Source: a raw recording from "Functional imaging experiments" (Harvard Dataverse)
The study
The authors use two-photon imaging of one mushroom body output neuron type (MBON03, MBON04 or MBON22) per fly, in 27 tethered adult Drosophila. Each has five 5-minute trials: alone, before, during, 1 h after and 2 h after; the first is the control.

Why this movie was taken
It is the fifth trial of one head-fixed female on an air-supported ball, inferred single-housed from the label "iso", 2 h after a second fly entered the arena, still together. Nobody selected it for what it shows. MBON04 (MBON-beta'2mp-bilateral) neurites express GCaMP6s and tdTomato. Three panels show one field: top, GCaMP6s (green, calcium); middle, dF/F (black 0 or less, through purple and orange, to pale yellow 1 or more; F0 is each pixel's 20th percentile in this movie); bottom, tdTomato (magenta, calcium-insensitive). Single plane, 0.311 µm/pixel, orientation unknown; 300 frames 1.00 s apart, 0 to 300.6 s, each averaging 8 raw frames. Rigidly aligned and smoothed; exposed edges filled by reflection; contrast set per movie. Drift, deformation and bleaching are uncorrected, so changes shared with tdTomato may not be calcium. The authors excluded the first minute because scan onset may affect fluorescence. No timed stimulus; walking and encounters are not shown.

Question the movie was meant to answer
Does calcium in MBON04 neurites change during this trial, where and when, and is any change separate from tdTomato?

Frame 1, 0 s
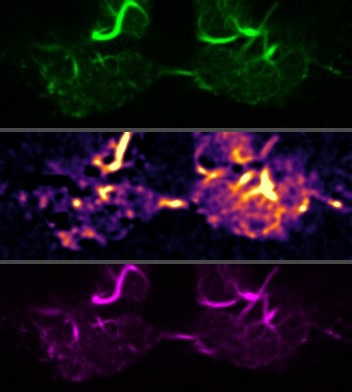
MBON04 is a mushroom body output neuron, one per hemisphere, known from other work to be glutamatergic. Its dendrites branch sparsely among Kenyon cell axons in the β'2mp compartment, where dopamine can reweight those synapses, and it sends dense axons to both hemispheres (PMC4273437). Here thick trunks lie beside two fine, basket-like arbors, joined by a thin neurite that probably crosses the midline. With orientation unknown and a single plane, I can't assign each branch to dendrite or axon, and either arbor may contain processes from both cells.

When MBON04 depolarises, calcium entry should brighten GCaMP6s while tdTomato, filling the same neurites, stays steady. The trial asks whether that happens spontaneously in a fly that has had company for two hours. Walking and encounters are hidden, so any change cannot be tied to behaviour.

At the start, the arbor beside the forked trunk has broadly raised dF/F through its fine branches and most strongly in the fork, while its partner is patchier. Calcium may be higher on that side. High values on the other thick trunks and the connecting neurite are less telling, since several are flanked by values at or below zero, as expected if the tissue is slightly displaced. One frame cannot show whether tdTomato is also elevated, and this is the excluded first minute, so the state is not yet evidence of activity.

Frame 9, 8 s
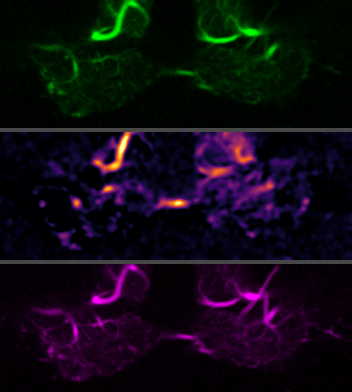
MBON04 probably loses calcium in the arbor beside the forked trunk over these eight seconds. GCaMP6s fades by about a third in its fine branches, and further in the fork and the oblique neurite above, while tdTomato keeps all three clearly visible. That mismatch is hard to explain by movement alone.

The fall in the fine mesh is uneven: steep in the first second, level from 1 to 5 s, then steep again. The fork and oblique neurite keep falling through that plateau, so it is not a simple pause of the whole cell. The trunks and connecting neurite also brighten then, so movement may contribute.

The partner arbor dims less, and one curved branch at its outer edge becomes clearer in both reporters, pointing to a shift in focal plane. dF/F persists on the thick trunks and connecting neurite, consistent with an altered baseline. Three other trials of this fly also start high and fall over their first 10 to 20 s, so this decline probably belongs to scan onset, either a true response to the laser or an effect on the sensor, rather than to spontaneous activity.

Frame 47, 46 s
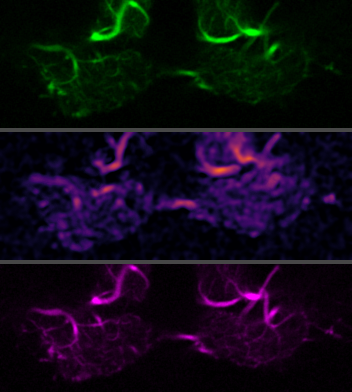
MBON04 probably admits calcium into both arbors together, twice. Both reach their lowest GCaMP6s at about 21 s and brighten by 25 s, by about a third in the fork-side mesh and a fifth in its partner. They fade together to a second low at 32 s, then rise again by 36 to 37 s, each by about a quarter. Both then stay moderately elevated to 46 s. The partner looks patchier in dF/F because its changes are smaller. tdTomato barely changes in either fine arbor during these rises, which favours calcium over focus as the main cause.

The matched timing suits a common drive. Kenyon cells could be active on both sides, but MBON04 also projects to both hemispheres, so activity in one cell might appear in both arbors.

Movement still shapes the partner's picture: at 25 and 46 s its thick trunk loses signal and its outer curved branch gains it in both reporters, so the broad appearance of its rises at those moments is partly displacement. Renewed rises are harder to blame on simple settling after scan onset, although this is still the excluded minute.

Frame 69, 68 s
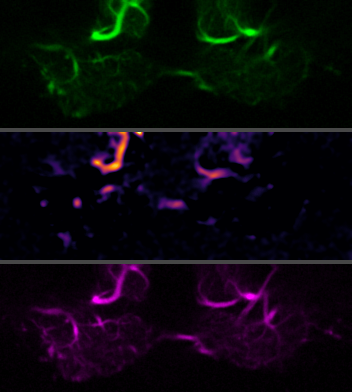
MBON04 returns to low calcium, but tissue movement accounts for much of the last step on the fork side. The partner loses most of its dF/F by 50 to 52 s while the fork-side mesh weakens only slightly. Both brighten again together at 54 to 57 s and fade together by 61 s. The fork side therefore keeps more signal during the dip, yet the shared second rise argues against fully separate drive.

From 63 to 68 s the fork-side plane changes. tdTomato falls by about a quarter in the fork, more in the oblique neurite and about a tenth in the fine mesh, so their dF/F is driven below baseline partly by displacement. GCaMP6s in the mesh falls about twice as much as tdTomato, and the partner's GCaMP6s also falls more than its tdTomato, so some calcium is probably lost as well. This decline spans the end of the excluded minute, but it is not clean evidence of a calcium change in the fork or oblique neurite. The partner trunk's rise is similarly uncertain.

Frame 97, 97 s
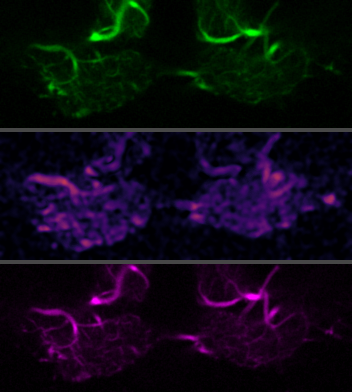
MBON04 stays mostly quiet until about 89 s, then probably admits calcium across both arbors together. Between 68 and 89 s, GCaMP6s shows only weak, brief rises: at 73 s in both arbors, at 77 s mainly in the partner, and at 84 s in both again. From 90 s the two meshes climb together, and by 97 s dF/F is moderately raised throughout the fine branches on both sides, with little change in their tdTomato. The fork gives further support: its GCaMP6s rises by more than half between 68 and 97 s while its tdTomato recovers only slightly. The oblique neurite is weaker evidence, because it regains much tdTomato over the same period.

This bilateral rise suggests shared drive. Kenyon cells active in both hemispheres could supply it, as could activity in MBON04 cells whose own branches reach both sides.

The tissue also moves. The partner's outer curved branch sharpens in both reporters, while its thick trunk loses dF/F and narrows in tdTomato, so the trunk's fall is not evidence of less calcium, and focus may add to the partner's rise.

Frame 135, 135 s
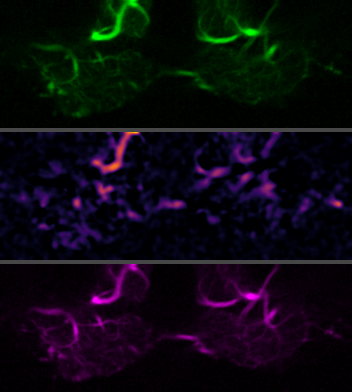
MBON04 probably lets one shared calcium rise fade, then holds a second, weaker one for about ten seconds. The rise seen at 97 s declines unevenly, with a brief recovery at 102 s, and is nearly gone from the fine branches by 107 to 110 s. Both arbors then brighten together within a second at 111 s, by about 15% in GCaMP6s with about 1% in tdTomato. They stay modestly raised, with small dips, until about 121 s and are quiet by 124 s. So abrupt a common onset strengthens the case for shared drive. A plateau longer than one brief transient suggests that the drive continues or repeats.

The partner's outer curved branch helps separate calcium from focus: its dF/F is still high at 103 and 122 s while the fine branches dim, so a return of that focal position alone does not explain the arbor rises. That branch and the partner's thick trunk alternate, and at 135 s the trunk is high as the branch fades in both reporters, which points to tissue movement. The faint rise at 129 s extends outside the neurites and appears in tdTomato too, so it is weak evidence of MBON04 activity.

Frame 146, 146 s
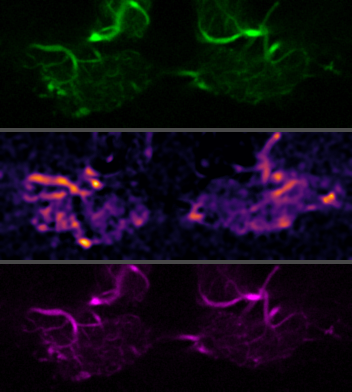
MBON04 probably admits calcium in both arbors twice more, about five seconds apart, the second time more strongly. Both arbors are quiet at 139 s. Their fine branches rise together in GCaMP6s by 141 s, fade to near baseline by 144 s, then rise again by 146 s, without matching brightening in most of the tdTomato-filled mesh. Brief bursts of Kenyon cell input reaching both hemispheres could produce this.

Both pulses also coincide with tissue movement: the partner's outer curved branch gains dF/F as its thick trunk loses it, and by 146 s tdTomato changes the same way. The brightest patches, including that branch and an arching branch beside the fork that sharpens in both reporters, therefore overstate the calcium change. At 142 s, however, the trunk has partly recovered while both arbors remain raised, which suits calcium decaying after the displacement eases. The fly may be moving its body as MBON04 activates, but walking is not shown.

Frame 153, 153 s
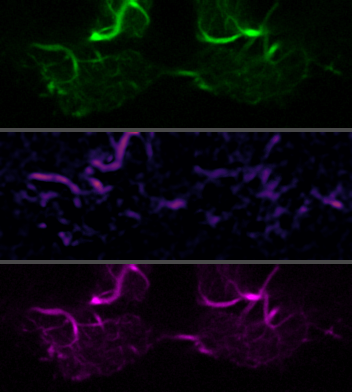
MBON04 clears calcium from both arbors over about three seconds, so the stronger pulse at 146 s was a brief event rather than the start of a sustained state. In GCaMP6s, the fine mesh beside the fork dims step by step and is near baseline by 149 s, and the partner's mesh falls with it, while tdTomato still outlines both. A smooth decline at this speed suits calcium being pumped out after input stops, plus the sensor's own slow decay.

Tissue position does not explain the fall well: at 148 and 149 s the partner's thick trunk is still low and its outer curved branch still raised, as at the peak, yet the arbors have dimmed. This strengthens the calcium reading of that pulse.

A fainter rise in both arbors at 151 s is gone by 153 s, but the surroundings lift slightly too, so it may not be renewed Kenyon cell drive. The trunk's recovery from 152 s probably reflects the tissue shifting back.

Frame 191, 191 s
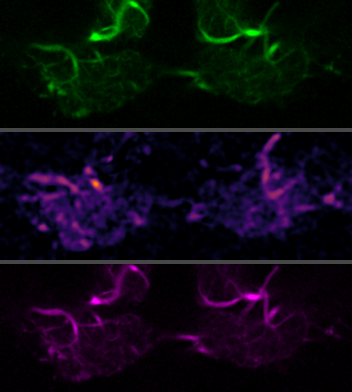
MBON04 probably moves from quiet into repeated calcium rises. The partner's mesh rises most at 158 to 163 s. The fork-side mesh barely lifts then, although the small process beyond it brightens in GCaMP6s with little change in tdTomato, so this event may not be strictly one-sided. A tissue shift at 157 s also coincides with its onset. The fork-side mesh rises at 164 s as the partner fades, both are raised at 172 to 173 s, and both are quiet again by 178 to 180 s. They rise together at 185 s, nearly return to baseline at 189 s and rise again by 191 s, so the interval ends with two bursts about six seconds apart. Shared drive could explain these last rises, while the earlier mismatch keeps some local or one-sided drive possible.

Tissue position explains the final rises poorly. The partner's thick trunk is raised at 185 s and low at 191 s, yet both arbors are active at each; at 178 s the trunk is also low, but the arbors are quiet. In GCaMP6s, the mesh, fork and oblique neurite are brighter at 191 than at 153 s without a matching tdTomato gain, favouring calcium. The partner's outer curved branch, brightest when the mesh is silent around 178 s, mostly reports movement.

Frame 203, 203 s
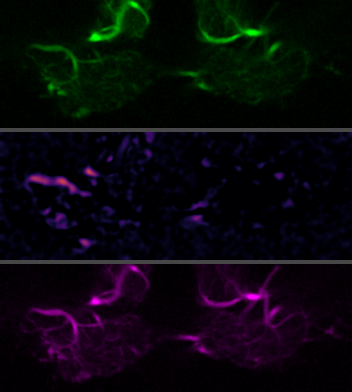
MBON04 probably holds calcium high in both arbors for several seconds, then clears it by 199 s, so the rise seen at 191 s outlasts the pulse at 146 s. The fork-side arbor strengthens to a peak at 193 s while its partner stays moderately raised. Both weaken at 195 s and, after an uneven, movement-disturbed moment at 197 s, fall to near baseline, with only a faint residue in the partner. Continuing or repeated Kenyon cell bursts could sustain such a rise, and calcium extrusion after input stops would explain the decline.

Tissue position offers a useful control. The partner's outer curved branch is raised and its thick trunk low at both 191 and 203 s, yet the mesh is active only at 191 s. The fork and oblique neurite also lose GCaMP6s by 203 s while tdTomato keeps them bright and sharp, which is hard to attribute to focus. The late dF/F on the curved branch is probably displacement, since the surrounding mesh stays quiet.

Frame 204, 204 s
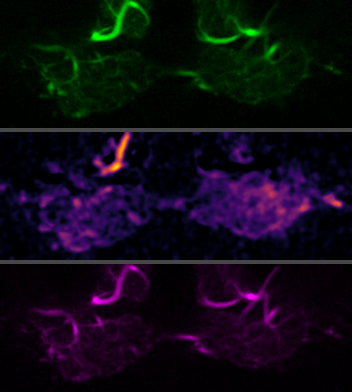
MBON04 probably admits calcium into both arbors within about a second, ending the quiet seen at 203 s. GCaMP6s rises by more than a third across the fork-side mesh and by about a fifth in the partner, while tdTomato changes by only about 1% and 3%. The fine branches on each side brighten together. Near-synchronous drive to both sides could produce so fast an onset, with unequal strength or sensitivity; Kenyon cells are one likely source. The small process beyond the fork-side arbor doubles its GCaMP6s while its tdTomato gains only a few per cent, so calcium probably enters beyond the mesh too.

The tissue moves at the same moment: the partner's thick trunk gains dF/F while its outer curved branch loses it, and tdTomato follows in both. At 146 s the arbors rose during the opposite shift, so no single displacement explains both pulses, although movement and MBON04 activity may still start together. The high values on the trunk are therefore weaker evidence of calcium than the broad rise in the mesh.

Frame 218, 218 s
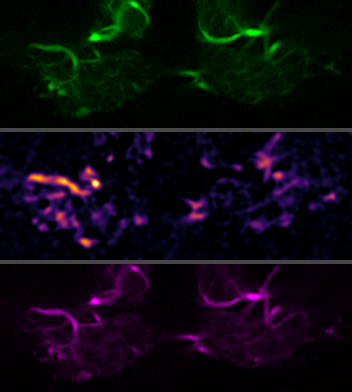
MBON04 probably holds calcium high in both arbors for about 13 s, the longest well-supported rise since the excluded minute. The activity is strongest at about 206 s, especially on the fork side, where GCaMP6s signal now includes the fork and oblique neurite. It then declines in steps, with partial recoveries at 210 and 214 s after dips at 209 and 212 s. This is too long and too uneven for one brief burst, so the drive, perhaps Kenyon cell input, probably repeats before the previous calcium has cleared. The last fall, from 216 to 218 s, leaves only traces in the fine branches and thicker processes, suggesting that the drive ends while calcium extrusion continues.

Tissue movement does not track this course. The partner's outer curved branch and thick trunk swap dF/F several times while both arbors stay raised. At 218 s the curved branch is also brighter in tdTomato, so its high dF/F, and probably the patches on the connecting neurite, mostly report displacement.

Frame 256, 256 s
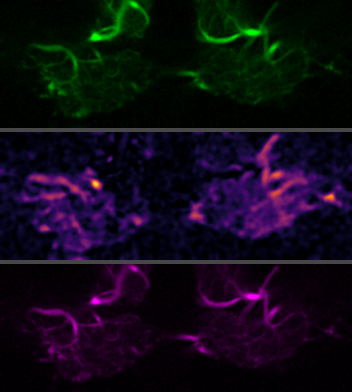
MBON04 probably fires at least three more bouts of activity, each clearing before the next. After quiet from 220 to 225 s, calcium rises in both arbors from 226 s, peaks at 231 s and is gone by 236 s. It returns abruptly, climbing between 238 and 240 s to at least the same height on the fork side, and has faded by 246 s. A third bout builds from about 253 to 256 s. Each return is larger on the fork side, where GCaMP6s also brightens in the fork and oblique neurite. Shared drive with unequal strength or sensitivity on the two sides could explain this. The bouts differ in speed of onset and in spacing, about 9 and 16 s apart, so they do not establish a rhythm.

tdTomato shows no pulses of matching size in the mesh. The fall from 240 to 250 s is the clearest case: the curved branch stays bright and the connecting neurite keeps a similar pattern while the mesh goes from broadly active to silent. A brief tissue shift at 227 s, when the partner's thick trunk brightens and the curved branch dims in both reporters, falls during the first rise but is over well before its peak.

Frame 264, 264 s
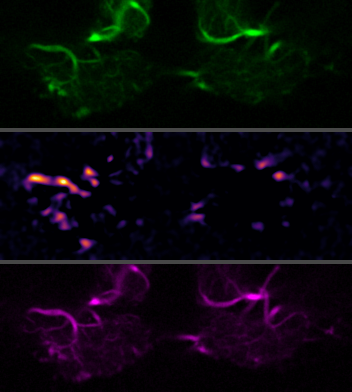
MBON04 clears calcium from both arbors, so the rise at 256 s ends as another discrete bout. The mesh is still raised at 257 s, falls steeply by 259 s and is almost silent by 260 s. The two sides drop together, which fits a shared loss of drive followed by calcium extrusion.

The fork and oblique neurite keep some dF/F at 260 s, after the mesh is nearly silent, then lose most of it by 264 s. Thicker processes probably clear calcium more slowly because they have less membrane per volume. tdTomato keeps the oblique neurite and the small process beyond the fork-side arbor visible as GCaMP6s fades in both, which supports calcium loss in those processes too.

From 261 s, the partner's curved branch and compact spots near the fork brighten, peaking at 263 s over silent mesh. Such isolated gains probably reflect displacement, not renewed firing.

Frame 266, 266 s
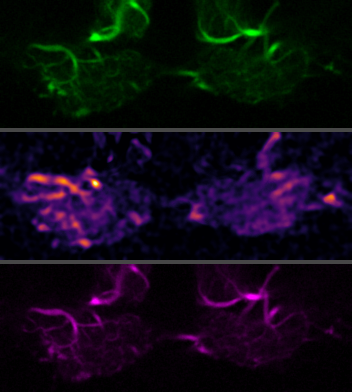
MBON04 probably begins another bout of activity after about five quiet seconds, admitting calcium into both arbors over roughly two seconds. At 265 s, GCaMP6s rises weakly and patchily in the mesh on both sides, slightly more extensively in the partner. By 266 s it is about a third brighter than at 264 s in both meshes and includes the fork and oblique neurite. The near-simultaneous onset again suits a shared drive, perhaps Kenyon cell input, and the partner's equal share shows that the fork side does not always lead.

tdTomato changes by only a few per cent in the mesh, fork and small outer process as all gain GCaMP6s. The outer process rises with the mesh, so depolarisation probably spreads beyond the fine arbor. The partner's curved branch was already raised over silent mesh and is slightly lower now, so a return to its displaced position cannot explain the new rise, although its own dF/F remains unreliable.

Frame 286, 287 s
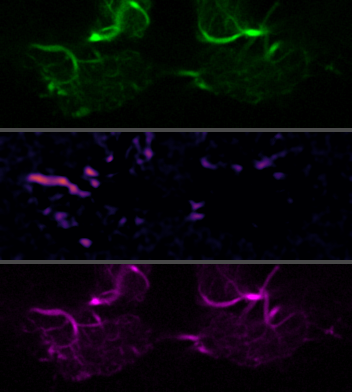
MBON04 probably strengthens the bout under way at 266 s to a peak at 267 s, lets it fall to a low at 272 s, then activates again, peaking at 278 s and clearing by 285 s. By 269 s the fine mesh has lost about half its dF/F, and at 271 to 272 s little remains. The patchy signal at 273 s, strongest beside the fork, is the start of the next rise rather than the end of the last. The fork-side mesh is broadly raised by 276 s while its partner is patchy, but both are filled by 278 to 279 s, which suits shared drive that is stronger or earlier on one side. This second bout builds over about six seconds, so its drive probably accumulates through repeated input.

Movement makes the dip harder to read: the partner's curved branch and compact spots flare at 269 and 284 s, and its thick trunk brightens in both reporters at 273 s. The final loss is more secure. The curved branch is still raised at 287 s, much as at 276 s, yet the mesh is silent, and GCaMP6s fades in the fork, oblique neurite and small outer process while tdTomato keeps all three clear.

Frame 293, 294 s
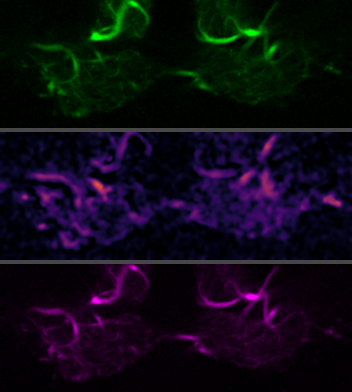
MBON04 probably begins another bout of activity, admitting calcium into both arbors in two steps rather than one clean rise. The mesh is nearly silent through 288 s, lifts faintly at 289 s and is weakly raised on both sides by 290 s. It becomes patchier at 292 s, then strengthens through 293 and 294 s, most evenly beside the fork. Successive bursts of Kenyon cell input could build calcium this way, with both hemispheres again recruited nearly together.

Movement clouds the dip: the partner's curved branch flares at 292 and 293 s as its thick trunk falls, and the two reverse by 294 s. But their states are similar at 292 and 293 s while the mesh strengthens, which favours calcium for the second step. The fork, oblique neurite and small outer process also gain GCaMP6s by 294 s without matching tdTomato brightening, so depolarisation probably extends beyond the mesh. Faint flecks outside the neurites mean that the weakest patches are uncertain.

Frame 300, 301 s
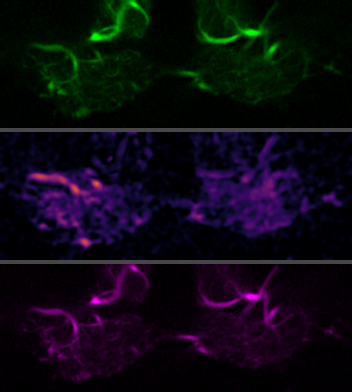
MBON04 probably clears the bout at 294 s within two seconds, then activates again as the trial ends, with calcium entering both arbors between 298 and 300 s. The fall to 296 s coincides with a movement, when compact spots and the partner's curved branch flare. The mesh keeps almost the same tdTomato through that fall, though, and it stays silent at 298 s when the flares have mostly gone, which supports real clearance.

The new rise fills both sides together, peaks at 300 s and is already weakening at 301 s, again suiting shared drive. The fork and small outer process gain about a fifth in GCaMP6s, much like the mesh, with little tdTomato change, so this activity probably reaches them as well. Only the outer process stays clearly below its 294 s level.

Over the trial, MBON04 shows repeated, mostly bilateral calcium bouts without matching tdTomato pulses in the mesh. What triggers them, including any social encounter, is not shown.

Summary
MBON04 collects Kenyon cell input in the β'2mp compartment and sends dense axons to both hemispheres (PMC4273437). Depolarisation should admit calcium and brighten GCaMP6s but not tdTomato. GCaMP6s starts high, most clearly beside the forked trunk, and falls over about 20 s. Other trials of this fly begin with a similar fall, so this is probably tied to scan onset. Both arbors then rise together near 25 and 36 s. The last fall, from 63 to 68 s, is partly tissue displacement on the fork side, where tdTomato drops too.

From about 90 s, MBON04 shows repeated, mostly bilateral bouts. Modest rises at 97, 111 to 121, 141, 146 and 164 to 173 s are followed by bouts at 185 s, 190 to 197 s and 204 to 217 s, the last being the largest and longest. Further bouts peak near 231, 240, 256, 267, 278, 294 and 300 s. The fork and oblique neurite rise in many of them. Shared Kenyon cell bursts could drive entry, with extrusion and slow sensor decay shaping each fall, but this movie shows neither Kenyon cells nor membrane voltage.

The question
Yes, with fair confidence, for both arbors after the first minute. From 203 to 206 s, GCaMP6s rises by about half in the fork-side mesh and 40% in the partner, while tdTomato rises by about 4% and 8%. Across the later trial, GCaMP6s varies about five times as much as tdTomato in the fork-side mesh and four times as much in the partner. The falls by 149 and 260 s, and the silence at 250 and 287 s with the curved branch still displaced, also separate calcium from tissue position. The two arbors change together, usually within a second.

Changes in the partner's thick trunk and curved branch and in the connecting neurite follow tdTomato closely, so they are not reliable calcium signals. tdTomato also declines by about 30% in the fork-side mesh, so slow trends are uncertain. The movie cannot reveal a trigger or social effect. The same fly shows similar bilateral bouts when alone, so company is not needed for them.

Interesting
1. The two arbors almost always activate together, with a partial exception at 158 to 163 s, when the partner leads. Kenyon cells active on both sides could explain this, but so could one MBON04 branching into both hemispheres. Inputs onto its axon, such as the one known from MBON-γ5β'2a (PMC7909955), are a third possibility. I am confident of the shared timing and not of its source. Labelling or silencing one MBON04 while imaging both sides would distinguish these.

2. Tissue movement and calcium are related: movement seen in tdTomato predicts about half of the mesh GCaMP6s variation, although the two arbors still agree closely once it is removed. In other flies, glutamatergic neurons as a group become more active during walking (PMC10168698). MBON04 may therefore accompany movement, or movement may distort the signal. My confidence in a neural link is low. Aligning walking records with volumetric, tdTomato-corrected calcium, alongside flies expressing a calcium-insensitive green protein, would separate these.

3. The fork and oblique neurite tend to trail the mesh by up to a second, and they keep calcium longer at 260 to 264 s. Thick processes may fill and clear more slowly. My confidence is moderate. Faster imaging with a voltage indicator could test spread, and modelling could test clearance.

